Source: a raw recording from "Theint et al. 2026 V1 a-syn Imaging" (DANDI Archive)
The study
The authors inject primary visual cortex (V1) of Thy1-jRGECO1a mice with alpha-synuclein pre-formed fibrils, which seed aggregates, or a control solution, and image the awake mice through a cranial window over the following months. They ask how cortical alpha-synuclein pathology affects spontaneous and visually evoked neuronal activity.

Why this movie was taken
It is one of many recordings, not chosen for what it shows, and may be uneventful. Awake, head-fixed mouse 432 faces a black screen 4 months after injection; whether it received fibrils or control is not stated. Two-photon imaging, single plane 34 µm deep in V1. jRGECO1a, a red calcium indicator, brightens in neurons and their processes when they fire; it does not report aggregates. Left: fluorescence, fixed contrast. Right: same field, dF/F above each pixel's 30th percentile, 0% (black) to +60% (white), smoothed; faint flickering grain is photon noise. Excerpt of 600 of 3000 raw frames (10 Hz), 4 averaged per frame: 150 frames, 0.4 s apart, 0 to 59.6 s. Pixels 1.1 µm, each panel about 410 µm wide. Rigidly aligned; motion in depth and bleaching uncorrected. No stimulus times apply.

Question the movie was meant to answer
What spontaneous calcium activity, if any, occurs in this field, where, and when?

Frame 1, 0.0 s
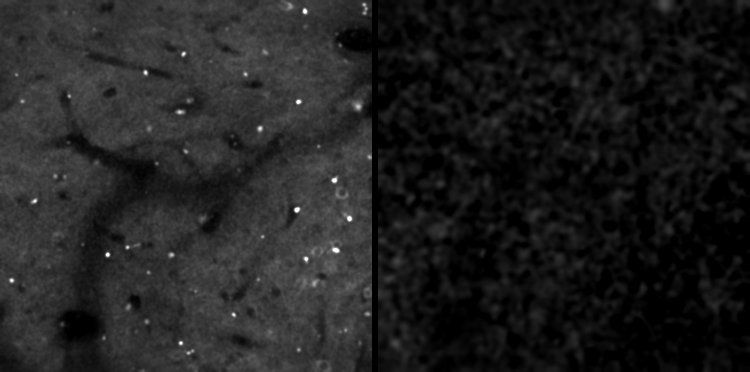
The plane lies in layer 1 of visual cortex, just under the pia, where cell bodies are sparse and most of the tissue is a felt of axons and dendrites. Because the Thy1 promoter drives jRGECO1a mainly in excitatory neurons, the diffuse glow probably comes largely from apical tufts of layer 2/3 and layer 5 pyramidal cells, together with axons. Normally, long-range and local inputs contact these tufts; when spikes or dendritic events open calcium channels, calcium binds the indicator and a branch or a patch of neuropil brightens for roughly a second. Unlabelled blood vessels leave the dark branching trunk and smaller gaps, and the trunk may also shade tissue beneath it. The few small rings could be cells with indicator-free nuclei. The compact bright puncta are probably indicator accumulations or autofluorescent granules, and cannot be read as alpha-synuclein aggregates.

The recording asks what these processes do without visual stimulation, four months after an injection of fibrils or control solution. At this moment the network looks quiet: dF/F stays near baseline with only noise-like grain, including in the enlarged region, and no dendrite or cell stands out clearly. Since bright puncta are just as flat, static brightness here does not indicate firing.

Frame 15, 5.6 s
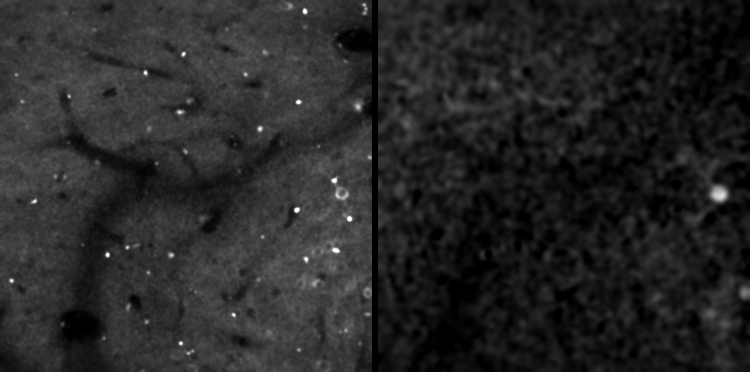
One of the ring-shaped cells now fires, the first clear somatic event in the recording. Between 4.8 and 5.6 s its rim of cytoplasm brightens around a still-dark nucleus, and its dF/F climbs from baseline to about 45%. This supports the earlier reading of the rings as cell bodies with indicator-free nuclei. So fast and large a rise probably reflects a burst of spikes opening voltage-gated calcium channels. Most layer 1 neurons in mouse cortex are inhibitory, so this cell's type remains open despite the Thy1 promoter. A second ring at the field's edge rises more weakly, while the bright puncta stay flat.

The neuropil lifts at the same moment, by about 10% on the far side of the vessel trunk and 7% around the active cell, and thin streaks suggest active dendrites or axons. Shared input could drive both, though one coincidence cannot show it. Because the puncta do not change with the neuropil, a focus shift is a poor explanation. Earlier, at 1.2 to 1.6 s, a neuropil patch lit up at the field's edge on the active cell's side, before any cell fired clearly; dimmer patches at 2.8 and 4.8 s may be similar brief local activity.

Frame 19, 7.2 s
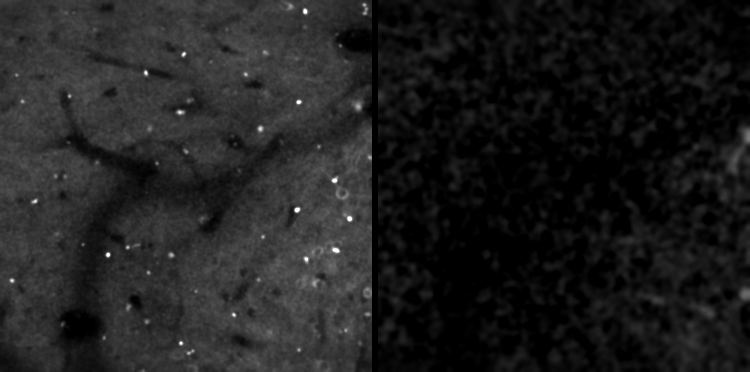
Activity passes between cells rather than spreading as one wave. The first cell has stopped firing: its dF/F roughly halves by 6.0 s and is mostly cleared by 6.4 s, as expected when calcium is pumped out and leaves the indicator. A small streak beside it at 6.0 s may be one of its dendrites. Meanwhile a third site, apparently a faint ring-shaped cell lower in the same cluster, brightens strongly at 6.0 to 6.4 s and fades by 7.2 s. The cell at the field's edge, only weakly active earlier, peaks at 6.8 s, then falls.

These staggered peaks on one side of the vessel trunk suggest loosely shared drive, perhaps a brief change in arousal, but three cells cannot establish it or show that one excites another. At 7.2 s a short process and patch light up at the edge near the first cell. The streaks across the trunk disappear within 0.4 s, but the neuropil as a whole stays about 5 to 6% above baseline through 6.8 s and falls only at 7.2 s, about when the cells stop. It therefore spans the somatic episode, as input shared by many dendrites and axons would.

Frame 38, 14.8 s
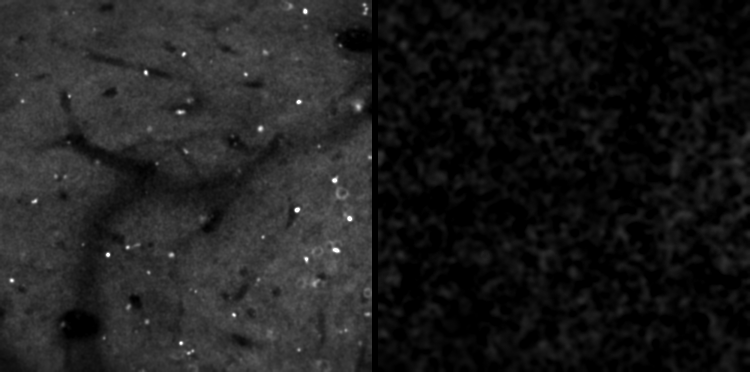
The local circuit falls back to low, patchy activity after the cluster of firing. The process beside the first cell is dark by 8.4 s, while the cell at the field's edge keeps a faint residue, from slow calcium clearance or a few late spikes. The first cell is not fully silent: at 10.4 s it brightens to about 20% dF/F, less than half its earlier peak, inside a patch of active neuropil, and both are nearly gone by 10.8 s. The joint rise fits a few spikes together with local input, though it does not show which came first.

The neuropil also acts without the cells. At 9.2 to 9.6 s it lifts by about 5% across much of the field, with short streaks again beyond the vessel trunk, then drops below baseline at 10.0 s. Shared input to many tufts and axons could do this without making the labelled cells fire strongly. A small patch among the previously active cells appears at 12.4 s, peaks at 12.8 s together with spots near the bottom border, and is gone by 13.6 s; it is probably a few dendrites or axons. The slight lift at 14.8 s barely exceeds the flicker.

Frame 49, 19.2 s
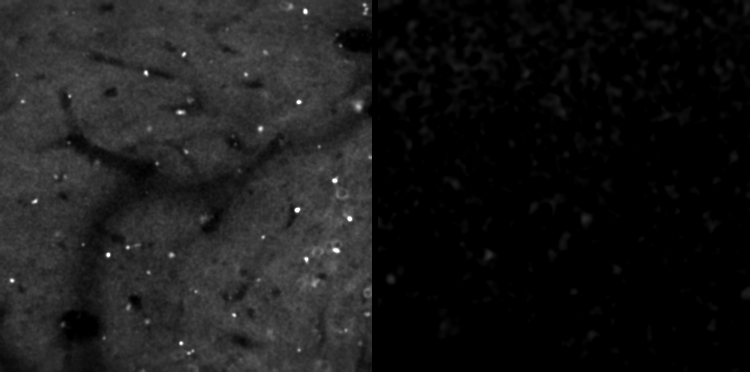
The cell at the field's edge fires again, twice: it is bright at 15.6 s, almost back to baseline at 16.4 s, bright again at 17.6 s, then fading. Clearance between the peaks indicates separate spike bursts rather than one lingering calcium rise. This cell is intermittently active, probably through recurring input or changes in its own excitability. The first cell stays quiet, so there is no shared burst like the earlier one.

Weak signals appear among the clustered cells: two sites at 17.2 s, a dim ring-like site near 17.6 s, then a compact spot at 18.4 s with short, thin streaks below. These may be a weakly active cell and nearby dendrites or axons. Across the vessel trunk a compact site, lying on a small rounded profile, brightens at 18.0 s and is still bright at 18.4 s, probably another cell firing weakly. A neuropil patch at 16.8 s is brief. By 19.2 s most of the field is unusually dark, as expected if the neuropil has fallen quiet, since the steady puncta do not dim with it.

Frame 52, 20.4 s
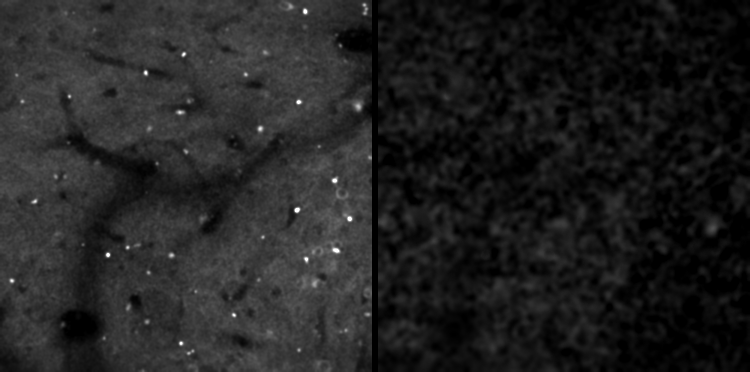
The neuropil lifts briefly across both sides of the vessel trunk, then settles without any ring-shaped cell firing strongly. It climbs from about 2% below baseline at 19.2 s to about 11% above it at 20.0 s, and more than half of that is gone by 20.4 s. Shared input to many tufts and axons is the likely cause: neuropil fluctuations in mouse V1 are known to be coherent over at least 200 µm (PMC5519560). The bright puncta keep their brightness through the rise and fall, so a shift in focus is a poor explanation, and the blood-filled vessels stay dark, so stray light is too.

More local signals ride on this lift. At 19.6 s thin, obliquely aligned streaks and a compact spot appear on the active cells' side, probably segments of dendrite or axon. Another short streak near the cells at 20.0 s is followed by a small spot close by at 20.4 s, against falling background. Both are weak, and the first cell and the edge cell show no clear transient.

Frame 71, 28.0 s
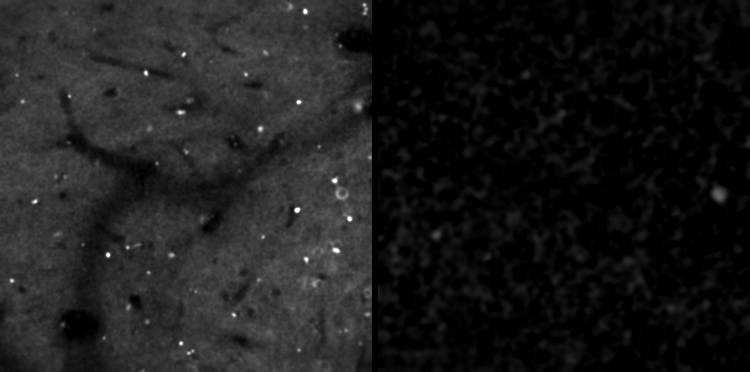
The most clearly outlined ring-shaped cell, the one that fired first, becomes active repeatedly, so it too is intermittent. It is already bright at 20.8 s, peaks at about 30% dF/F at 21.6 s, has mostly cleared by 22.0 s and is near baseline at 22.8 s. It fires again, almost as strongly, at 23.6 s, then more weakly at 27.6 to 28.0 s. The returns to baseline mark separate spike episodes with calcium cleared between them; the first, lasting about a second, probably needed sustained or repeated spiking.

Other elements of the cluster join at different moments. At 21.6 s a spot with thin branches lights up lower in the cluster, probably dendrite or axon. At 22.4 s, while the first cell is quiet, a second ring-shaped cell that had been silent brightens by about 20%, with spots near the first cell and at the field's edge. Neuropil around and below the cluster stays raised from 22.4 to 23.6 s, then nearly everything is dark until a shallow lift at 25.6 s. The first cell's strongest firing therefore comes both with and without a broad neuropil rise.

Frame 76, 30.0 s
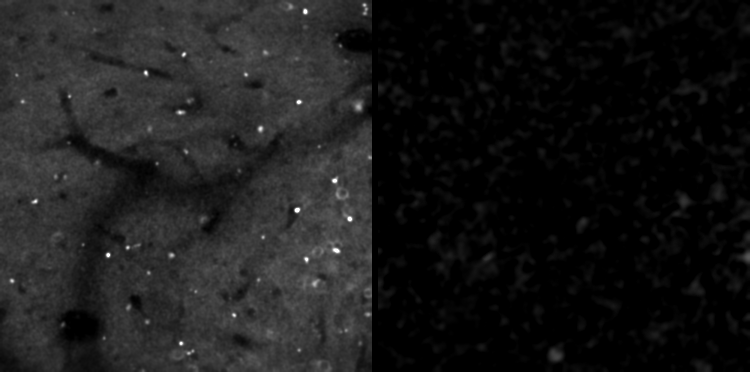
The strongest local neuropil event so far flares around the clustered cells. At 29.6 s a branching patch lights up from the first cell to the field's edge, about 17% above baseline against about 5% elsewhere, probably dendrites and axons driven together by shared input. The first cell, dark at 28.4 s, glows faintly at 29.2 s and reaches about 35% dF/F at 29.6 s. The most active spot, at the edge, is brighter still, so the first cell is one participant rather than the obvious source. The ring-shaped edge cell lower down flashes earlier, at 28.8 s, and is dim by 29.2 s, again staggered; a ring at the bottom border brightens faintly with the flare.

Nearly everything collapses by 30.0 s, leaving only a residue at the edge. Such a fall is possible for calcium alone: in Thy1-jRGECO1a mice the indicator's signal halves in about 110 to 180 ms (PMC6181368). The puncta barely change across the flare, and its confinement to the cluster also favours real local activity.

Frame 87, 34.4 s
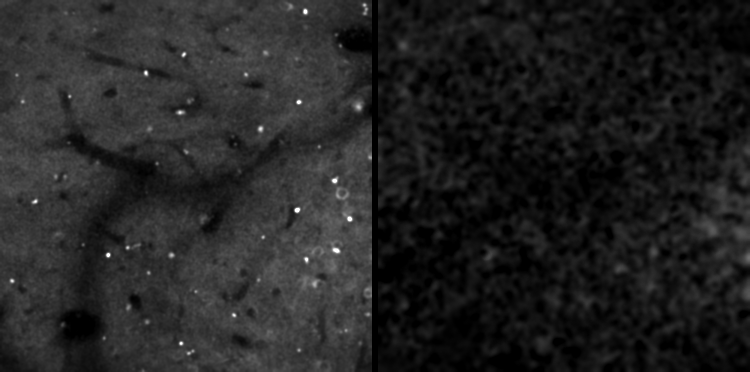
The circuit stays nearly silent for about four seconds after the flare, then the neuropil around the clustered cells begins to rise again. The edge residue has cleared by 30.8 s. Only small signals follow: a weak spot at 31.2 to 31.6 s matching the ring-shaped cell at the field's edge, and a shallow neuropil lift at 31.6 to 32.0 s, mostly across the vessel trunk, which fades without clear firing in any cell.

At 33.6 s the first cell glows weakly against an unusually dark field, perhaps a spike or two without matching neuropil activity.

From 34.0 s the patch that flared at 29.6 s brightens again, and by 34.4 s it is about 9% above baseline, roughly half the earlier flare, with the edge sites brightest and the first cell not standing out. The rest of the field follows to about 5%. The local start and the repeated location suggest recurrent shared input to nearby dendrites and axons, spreading into a broader, weaker rise.

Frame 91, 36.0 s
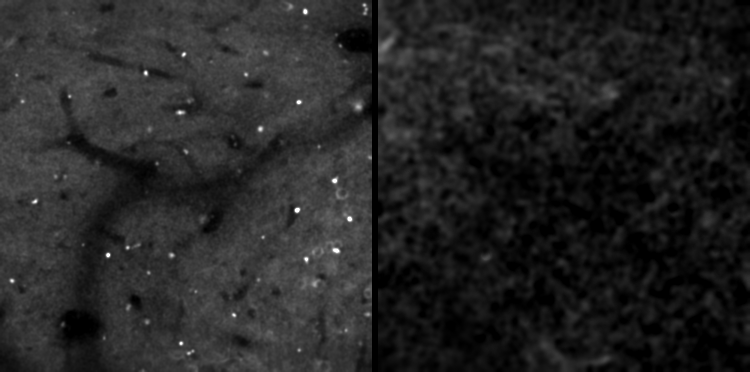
The rise around the clustered cells does not build into a second flare, and activity reappears mainly in the neuropil across the vessel trunk. The patch shrinks by 34.8 s, when the first cell glows weakly, and is gone by 35.2 s as dF/F falls across the field. From 35.6 s the neuropil lifts again, and by 36.0 s it is strongest on the far side of the trunk, about 8 to 11% above baseline against 4% around the cluster, with a short streak at the field's edge as the clearest signal. A thin curved process also lights up at the opposite border, on the cluster's side. Both are probably dendrites or axons carrying a brief calcium rise.

No ring-shaped cell fires strongly, so shared input to tufts and axons could drive this lift without recruiting the labelled cells. Its uneven spread is what a regional input would give, and the puncta keep their brightness, so a change of focus need not be invoked. The cluster therefore isn't the only active region, and its neuropil need not rise with the rest.

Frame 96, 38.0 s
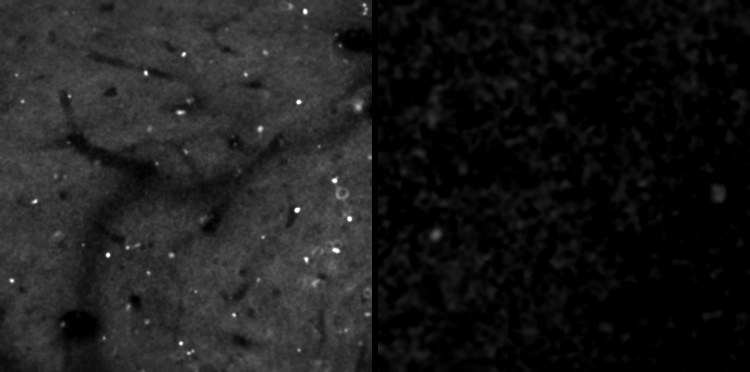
The ring-shaped cells resume firing one after another while the neuropil fluctuates, so somatic activity here need not follow a broad lift. The glow across the vessel trunk and the curved process are largely gone by 36.4 s, when a cell low in the cluster brightens. It peaks at 36.8 s and has mostly cleared by 37.2 s. It lies more than 30 µm from the third site active near 6 s, so it is a different cell. The first cell then rises at 37.2 s, peaks at about 34% dF/F at 37.6 s and is mostly cleared by 38.0 s, consistent with a short spike burst; the site active near 6 s brightens weakly with it.

Staggered firing thus returns with a partly different set of cells, which fits intermittent, loosely shared input better than a fixed chain. The neuropil rises by about 6% across the field at 36.8 to 37.2 s, between and during these bursts, and could carry some of that input. At 38.0 s a compact spot beyond the trunk, at the site that brightened at 18 s, is active against a dark field, probably the same cell.

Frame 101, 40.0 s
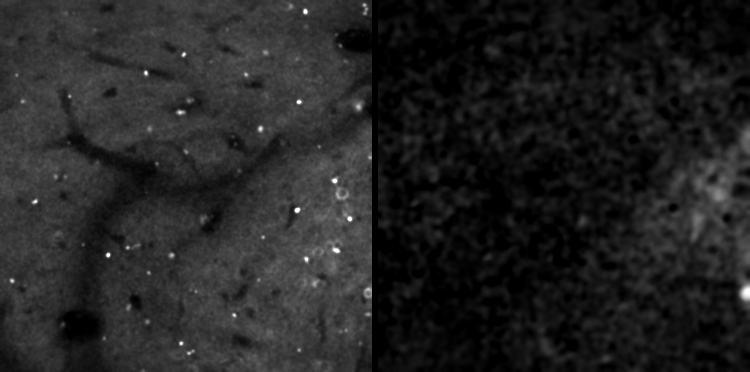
The neuropil around the clustered cells becomes active again, now building over more than a second. After near-silence at 38.4 s, when the spot beyond the trunk is almost gone, a small patch lights up at 38.8 s beside the first cell, which glows weakly again. By 39.2 s the rise spreads toward the field's edge, dips slightly at 39.6 s, then strengthens to about 14% at 40.0 s, while the neuropil across the vessel trunk reaches only 2 to 4%. One compact spot persists from 39.2 s and becomes a short streak by 40.0 s, probably a segment of dendrite or axon with sustained calcium.

The ring-shaped cell cut by the edge is faint at 39.2 and 39.6 s, then flares at 40.0 s, probably a spike burst, and the first cell has begun to rise too. Because the local neuropil rises first, shared input is plausible, though order alone cannot show that it drove the cells. Several bright puncta stay dark in dF/F within the patch and it returns to the same place, favouring real local activity over a change of focus.

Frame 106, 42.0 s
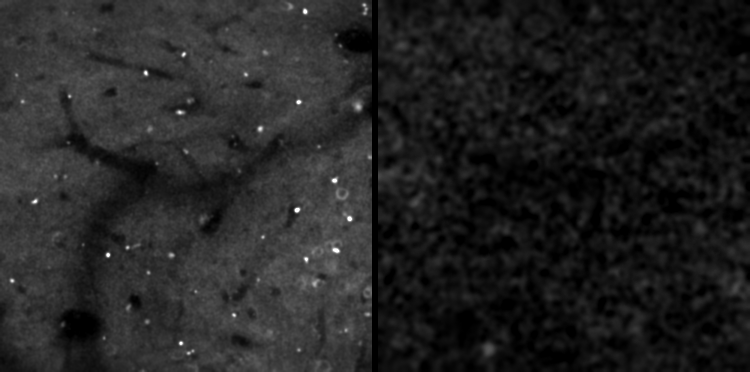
The activity that built up around the cluster now spreads to the whole field as the first cell fires. This cell's dF/F rises to about 46% at 40.4 s, while the cluster's neuropil is still at its peak, then falls by about a third by 40.8 s and is mostly cleared by 41.2 s, consistent with a short spike burst. Neuropil activity preceded the cell, which fits shared input but cannot prove it. The neuropil beyond the vessel trunk rises later: from about 2% at 40.0 s to 10% at 40.4 s and a peak near 15% at 41.2 s, when the cluster is already declining. Activity in axons and dendrites therefore reaches the far side up to about a second after the cluster, either by spreading or because separate inputs arrive in turn.

The ring-shaped cell cut by the edge stays bright until 41.2 s, fades at 41.6 s and is silent by 42.0 s. That plateau probably reflects continued or repeated spiking, with decay starting only once firing stops. A short process at the bottom border and small spots around the field brighten from 40.4 to 41.2 s, probably dendrites, axons or small cells. The puncta do not follow the lift, so focus does not explain it.

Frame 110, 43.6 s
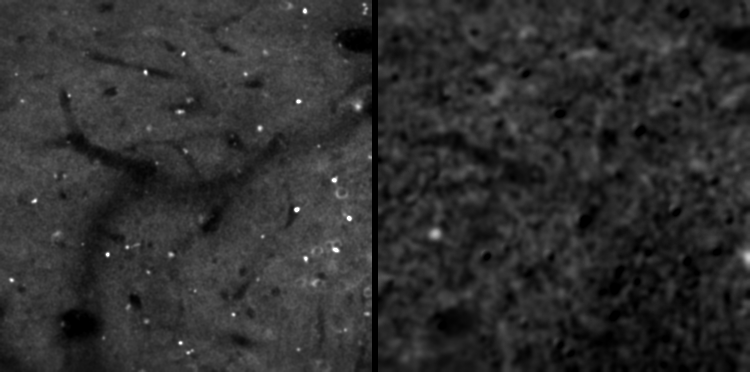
A cell on the far side of the vessel trunk from the cluster now fires while the rest of the circuit is nearly silent. dF/F falls to its lowest around the clustered cells by 42.8 s, just as a compact spot appears beyond the trunk; it strengthens at 43.2 s and is brightest at 43.6 s. The spot matches the faint rounded profile that was active at 18 and 38 s, so it is probably a cell body, and its stepwise rise fits continued spiking rather than one short burst. Somatic activity is therefore not confined to the cluster.

At 43.6 s the neuropil lifts abruptly, from about 2% to 12%, somewhat more beyond the trunk, with a short streak that may be dendrite or axon, and a site at the field's edge beside the cluster flares. The first cell stays quiet. The tissue slips sideways by about half a micrometre around this time, which can produce paired dark and bright edges, but it is too little to make the whole neuropil brighter. The puncta hold nearly the same brightness as 0.4 s earlier, so their dark dF/F spots are expected where the neuropil alone rises. Shared input is the likelier cause.

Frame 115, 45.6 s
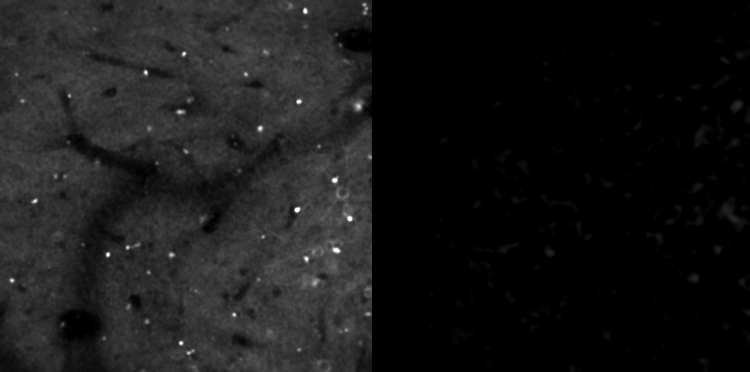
Firing passes from the cell beyond the vessel trunk back to the cluster, then the field falls silent. The far cell stays bright at 44.0 s, fades at 44.4 s and is almost dark by 44.8 s, as expected when spiking stops and calcium is cleared. The site flaring at the field's edge fades over the same period. At 44.4 s a site low in the cluster fires sharply. It sits several micrometres from the cell active near 37 s, on the other side of a bright punctum, so it is probably a close neighbour; it drops by more than half at 44.8 s but still glows at 45.2 s. A ring-shaped cell at the bottom border brightens with it and persists to 44.8 s.

At 44.8 to 45.2 s a small ring beside a bright punctum, about 30 µm below the first cell, also fires, with a streak of neuropil around it. Again the cells peak in turn rather than together. A thin process near the trunk glows weakly at 44.4 to 44.8 s. The diffuse neuropil lift ends earlier, by 44.4 s, and by 45.6 s the neuropil is about 6% below baseline. The puncta do not dim with it, so this is probably a real lull.

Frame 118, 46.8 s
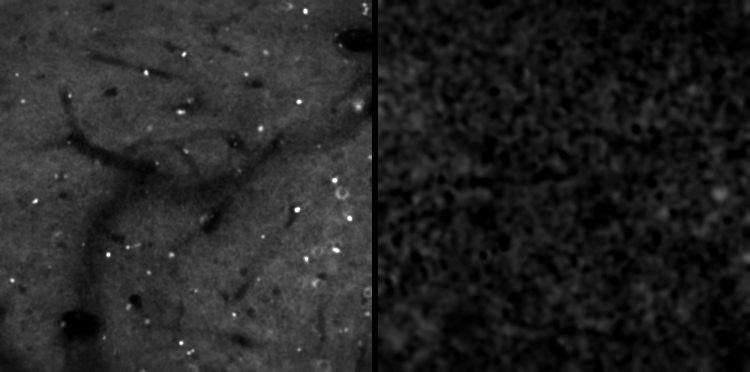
Cells on both sides of the vessel trunk fire together, ending the silence at 45.6 s. At 46.0 s the first cell rises to about 26% dF/F, the far cell active near 43.6 s brightens, and the site at the field's edge beside the cluster lights up. The far cell and the edge site peak at 46.4 s and are gone or mostly cleared by 46.8 s, consistent with short spike bursts. The first cell dips at 46.4 s and glows again, at about 20%, at 46.8 s, which suggests a second, smaller group of spikes. Loosely shared input could explain the near-coincidence across sites more than 300 µm apart.

The neuropil recovers more slowly, climbing steadily from its lowest level at 45.6 s to about 6% above baseline at 46.8 s and outlasting the bursts. It gains most on the far side of the trunk. Sideways movement stays below half a micrometre and the puncta hold their brightness, so this is better read as returning activity in dendrites and axons than as motion.

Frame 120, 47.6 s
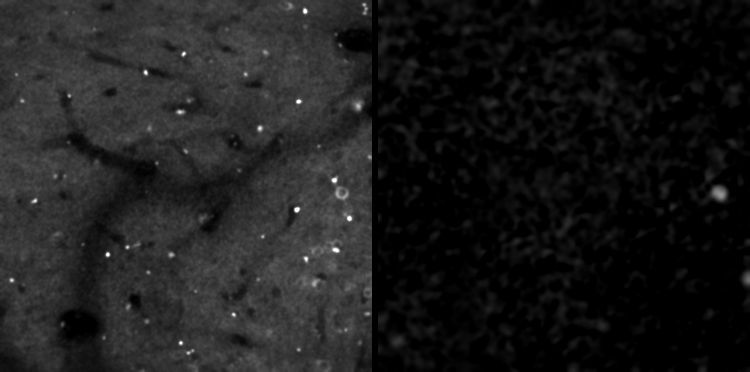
The first cell fires again as activity in the surrounding neuropil subsides. It glows weakly at 46.8 s and barely stands out at 47.2 s, then its dF/F rises to about 27% at 47.6 s around a sharp, bright ring, probably a short burst of spikes. A site at the field's edge, lower in the cluster, lights up in the same frame, so the two may share input, though one coincidence cannot show it.

The neuropil reaches about 8% at 47.2 s, strongest on the far side, with thin oblique streaks beyond the vessel trunk that are probably dendrites or axons, and is back at baseline by 47.6 s. Input to these processes could precede the cell's firing, as near 40 s. The quick collapse is compatible with this indicator's fast decay, and the puncta keep their brightness through it, so focus is an unlikely cause. Nor does focus explain the cell: another visible ring at the bottom border does not brighten now.

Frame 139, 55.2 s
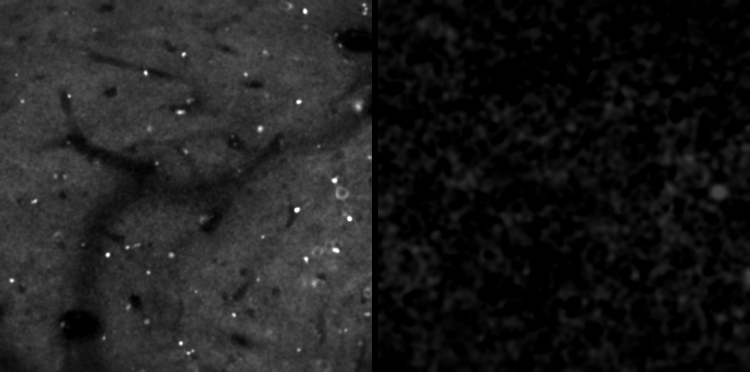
The first cell fires a second, stronger burst, activity moves to a cell low in the cluster, and then the first cell produces the largest somatic event so far. It falls back at 48.0 s, rises to about 37% dF/F at 48.4 s and clears by 50.0 s. At 49.6 s the low cell, the one active near 37 s, fires very strongly and fades over the next second. A compact spot far beyond the vessel trunk brightens with it from 49.2 to 50.0 s, and again at 50.8 and 52.8 s.

From 51.2 to 53.6 s the cluster's neuropil lifts weakly, and two sites at the field's edge brighten in turn, at 51.6 and 53.6 s. The field is nearly silent at 54.0 s. Then at 54.4 s the first cell flares to more than 60% dF/F, and thin processes radiating from it light up with it, probably its own dendrites and axon invaded by spikes. It is still at about 40% at 54.8 s and only glows at 55.2 s. Because the neuropil was quiet just before and rises only locally, this burst needed no broad build-up around it, though input from elsewhere or below the plane remains possible.

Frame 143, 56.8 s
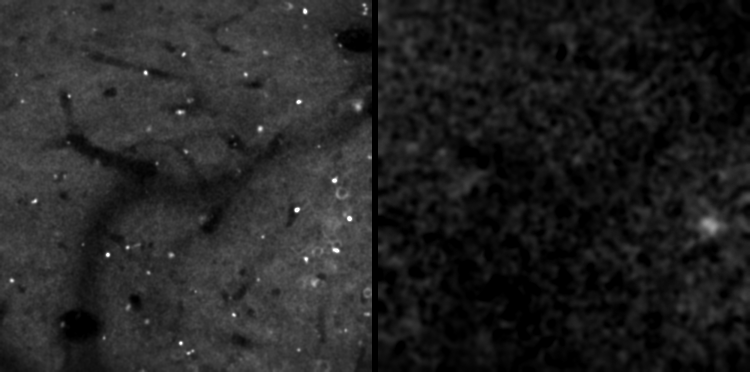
The first cell's large burst dies away, weak activity passes between sites in the cluster, then a new local signal flares near it. The cell's faint glow lasts through 55.6 s, slightly longer than clearance alone would suggest, so a few more spikes are possible; a short streak beside it may be dendrite or axon. It has nearly cleared by 56.0 s. The ring-shaped cell cut by the field's edge then brightens at 56.0 s and more than halves by 56.4 s, consistent with a short spike burst against an otherwise dark field. It lies slightly below the edge site that glowed at 55.2 s, so this is another staggered peak at a separate site.

At 56.8 s a compact spot with a diffuse, faintly streaked halo rises within one frame, about 35 µm below the first cell, probably a branching dendrite or a slightly out-of-focus cell. The same place lit up weakly at 12.8, 18.4 and 22.4 s, so it is a recurrent source. The neuropil lifts by about 6% in the same frame, most around the cluster and beyond the trunk, while the puncta do not brighten, so shared input is more likely than movement.

